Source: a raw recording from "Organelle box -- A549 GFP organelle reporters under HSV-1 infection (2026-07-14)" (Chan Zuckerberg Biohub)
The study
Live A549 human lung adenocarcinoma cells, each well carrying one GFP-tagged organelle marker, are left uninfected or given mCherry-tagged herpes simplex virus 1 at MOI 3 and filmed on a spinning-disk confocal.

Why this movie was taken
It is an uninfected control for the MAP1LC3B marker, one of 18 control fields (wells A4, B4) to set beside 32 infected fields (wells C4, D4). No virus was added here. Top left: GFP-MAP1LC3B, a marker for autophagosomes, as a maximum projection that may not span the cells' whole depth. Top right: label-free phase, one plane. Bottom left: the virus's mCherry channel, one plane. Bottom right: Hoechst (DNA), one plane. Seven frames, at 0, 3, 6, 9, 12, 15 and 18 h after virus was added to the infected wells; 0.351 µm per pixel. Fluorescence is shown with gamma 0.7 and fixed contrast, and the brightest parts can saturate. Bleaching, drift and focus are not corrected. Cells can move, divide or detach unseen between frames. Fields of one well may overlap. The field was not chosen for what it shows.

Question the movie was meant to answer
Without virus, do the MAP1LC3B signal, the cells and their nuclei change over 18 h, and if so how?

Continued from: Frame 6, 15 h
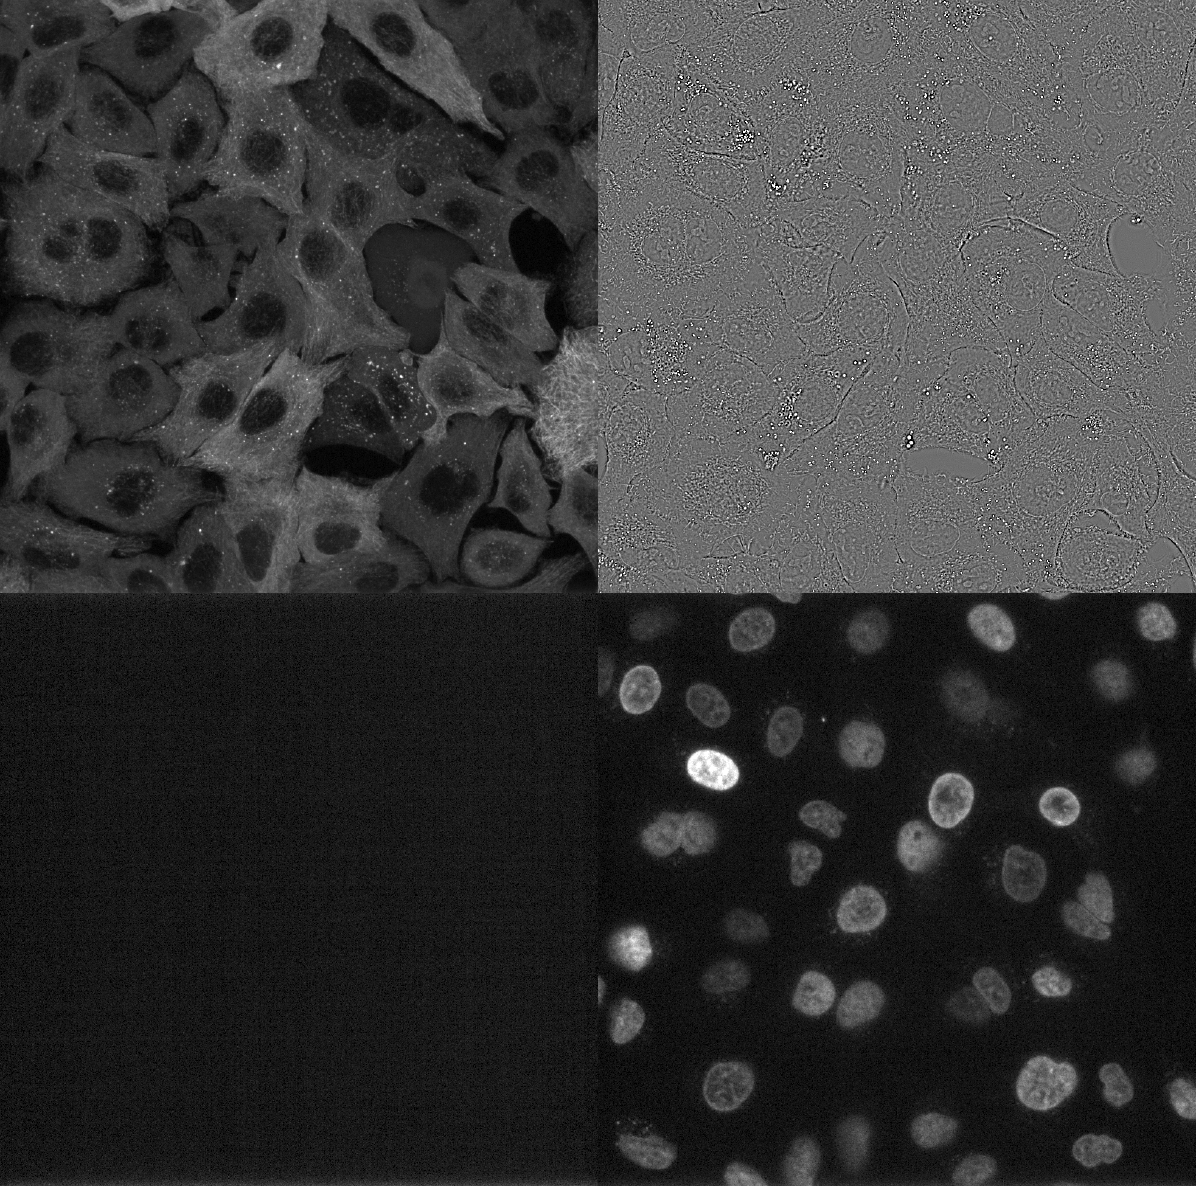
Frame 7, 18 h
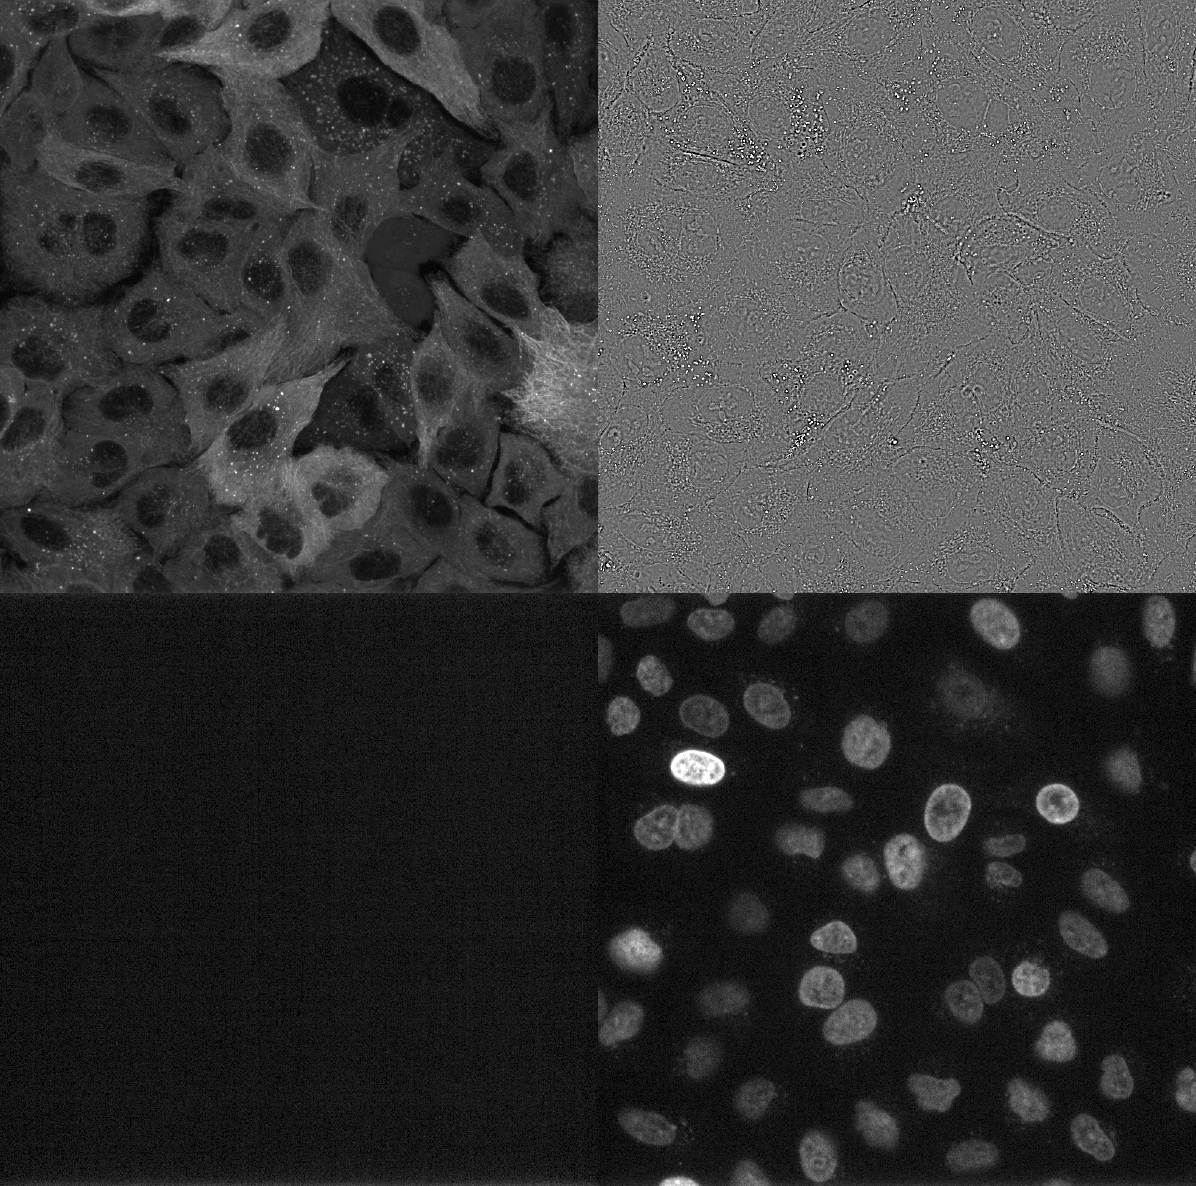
The uninfected cells end the movie still proliferating, with a burst of new daughter pairs, and their last large gaps have closed. The lower-right cell whose lobed nucleus has been visible since the start has probably divided: two smaller nuclei now lie in separate cells, so its abnormal nucleus did not stop it cycling. The dim low-expressing cell also appears to have become two smooth, dim cells, and an upper-left nucleus has given way to two smaller ones. Single large nuclei near the centre and at lower left have likewise been replaced by pairs in separate cells, probably two further divisions. All this probably happened between frames, since no clear mitotic figure is visible.

The recent daughters left of centre again deplete LC3 from their nuclei, as earlier pairs did. The daughters beside the dim cell have now moved apart. The left-hand pair of nuclei still shares one outline, favouring a lasting binucleate cell.

Puncta increase in the large upper cell, while the lower daughter with large LC3 bodies keeps many of them, now gathered around its nucleus. Over 18 h, then, autophagosome load fluctuates cell by cell without a sustained population-wide rise, though puncta alone cannot measure flux. LC3 fibres persist, and mCherry remains absent.

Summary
In these uninfected A549 cells, soluble LC3 fills the cytosol and is depleted from most interphase nuclei, and a small share sits on puncta that probably represent autophagosomes. At 0 h the cells formed a loose patchwork with spindle-shaped cells at its edges. By 3 h many had spread and become polygonal. They then divided repeatedly: recent daughters appeared by 6 h, three cells were in prophase or prometaphase at 9 h, a metaphase plate appeared at 12 h, and further daughter pairs followed at 15 and, most of all, 18 h. One division probably failed: left-edge daughters that were separate at 9 h shared one outline from 12 h on, as a binucleate cell would. Division, spreading and probably some migration raised the area covered by cells from about 59% to 95%, and nuclei in view, including those cut by the edges, rose from about 33 to about 56. Mitotic cells with an open nuclear envelope had smooth LC3 with few puncta and no dark nucleus. Most daughters flattened, depleted LC3 from their nuclei again and regained puncta. Puncta load also varied between interphase neighbours, between sisters and within single cells. Balanced autophagosome formation and clearance could produce this, but the movie measures neither rate.

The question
Yes, without virus all three change. The cells spread, divide and become crowded (0, 6 and 18 h). The nuclei pass through mitosis and multiply (9, 12 and 15 h), and small paired nuclei become common. LC3 puncta fluctuate cell by cell: the large upper cell loses its biggest bodies after 3 h and regains some puncta at 18 h, while the lower daughter pair gains large ones from 9 to 15 h. There is no population-wide rise. Puncta per cell area instead fall by about a third over 18 h, mostly by 6 h, while their total number in the field stays roughly constant; two other control fields also fall. Diffuse LC3 per cell area drops by about 30%, but the summed signal holds to 12 h and then rises, so spreading and thinning probably explain much of the dimming, more than bleaching. There is no mCherry signal and no clear cell death. The movie answers clearly for cells and nuclei, but only partly for LC3, because 3 h sampling misses turnover, spot counts depend on threshold and cell thickness, and flux was not measured.

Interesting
1. Cells in prometaphase or metaphase carry about 8-14 LC3 puncta per 1000 µm², against a typical 55-60 elsewhere, and the 6 h daughters regain puncta and nuclear depletion within 3 h. Other work shows that autophagy initiation is repressed in mitosis, but warns that LC3 puncta are a poor readout there (PMC7138195). Rounding may also hide puncta. I am confident of the pattern, not the cause. Imaging ATG13 or WIPI2 every minute with z-stacks would test it.

2. LC3 forms fibres, converging on a juxtanuclear focus in the prophase cell at 9 h and striking in the right-edge cell at 15 and 18 h. LC3 probably decorates microtubules, perhaps helped by high expression. I am fairly sure. A live tubulin dye, nocodazole and the lipidation-deficient G120A mutant would test whether the fibres need microtubules or lipidation.

3. The dim cell's nucleus stays brighter than its cytoplasm, by about 1.4-fold from 6 to 15 h, opposite to its neighbours, and its two probable daughters at 18 h still lack dark nuclei. In COS-7 and HeLa cells, nuclear enrichment of EGFP-LC3 is the usual state (PMC2843706), so its neighbours may be the unusual ones. The dim cell also has puncta, which suggests some working LC3, but cleaved GFP or autofluorescence could contribute. I am unsure which. Spectral imaging, sorting dim cells for a GFP immunoblot, and LC3 immunostaining would separate these.

4. The left-edge daughters probably became one binucleate cell between 9 and 12 h. I am fairly confident, because LC3, phase and a shared organelle ring agree through 18 h, but a membrane marker and faster imaging would be needed to exclude overlap. A control rate of failed division would matter when multinucleate cells are counted in infected wells.

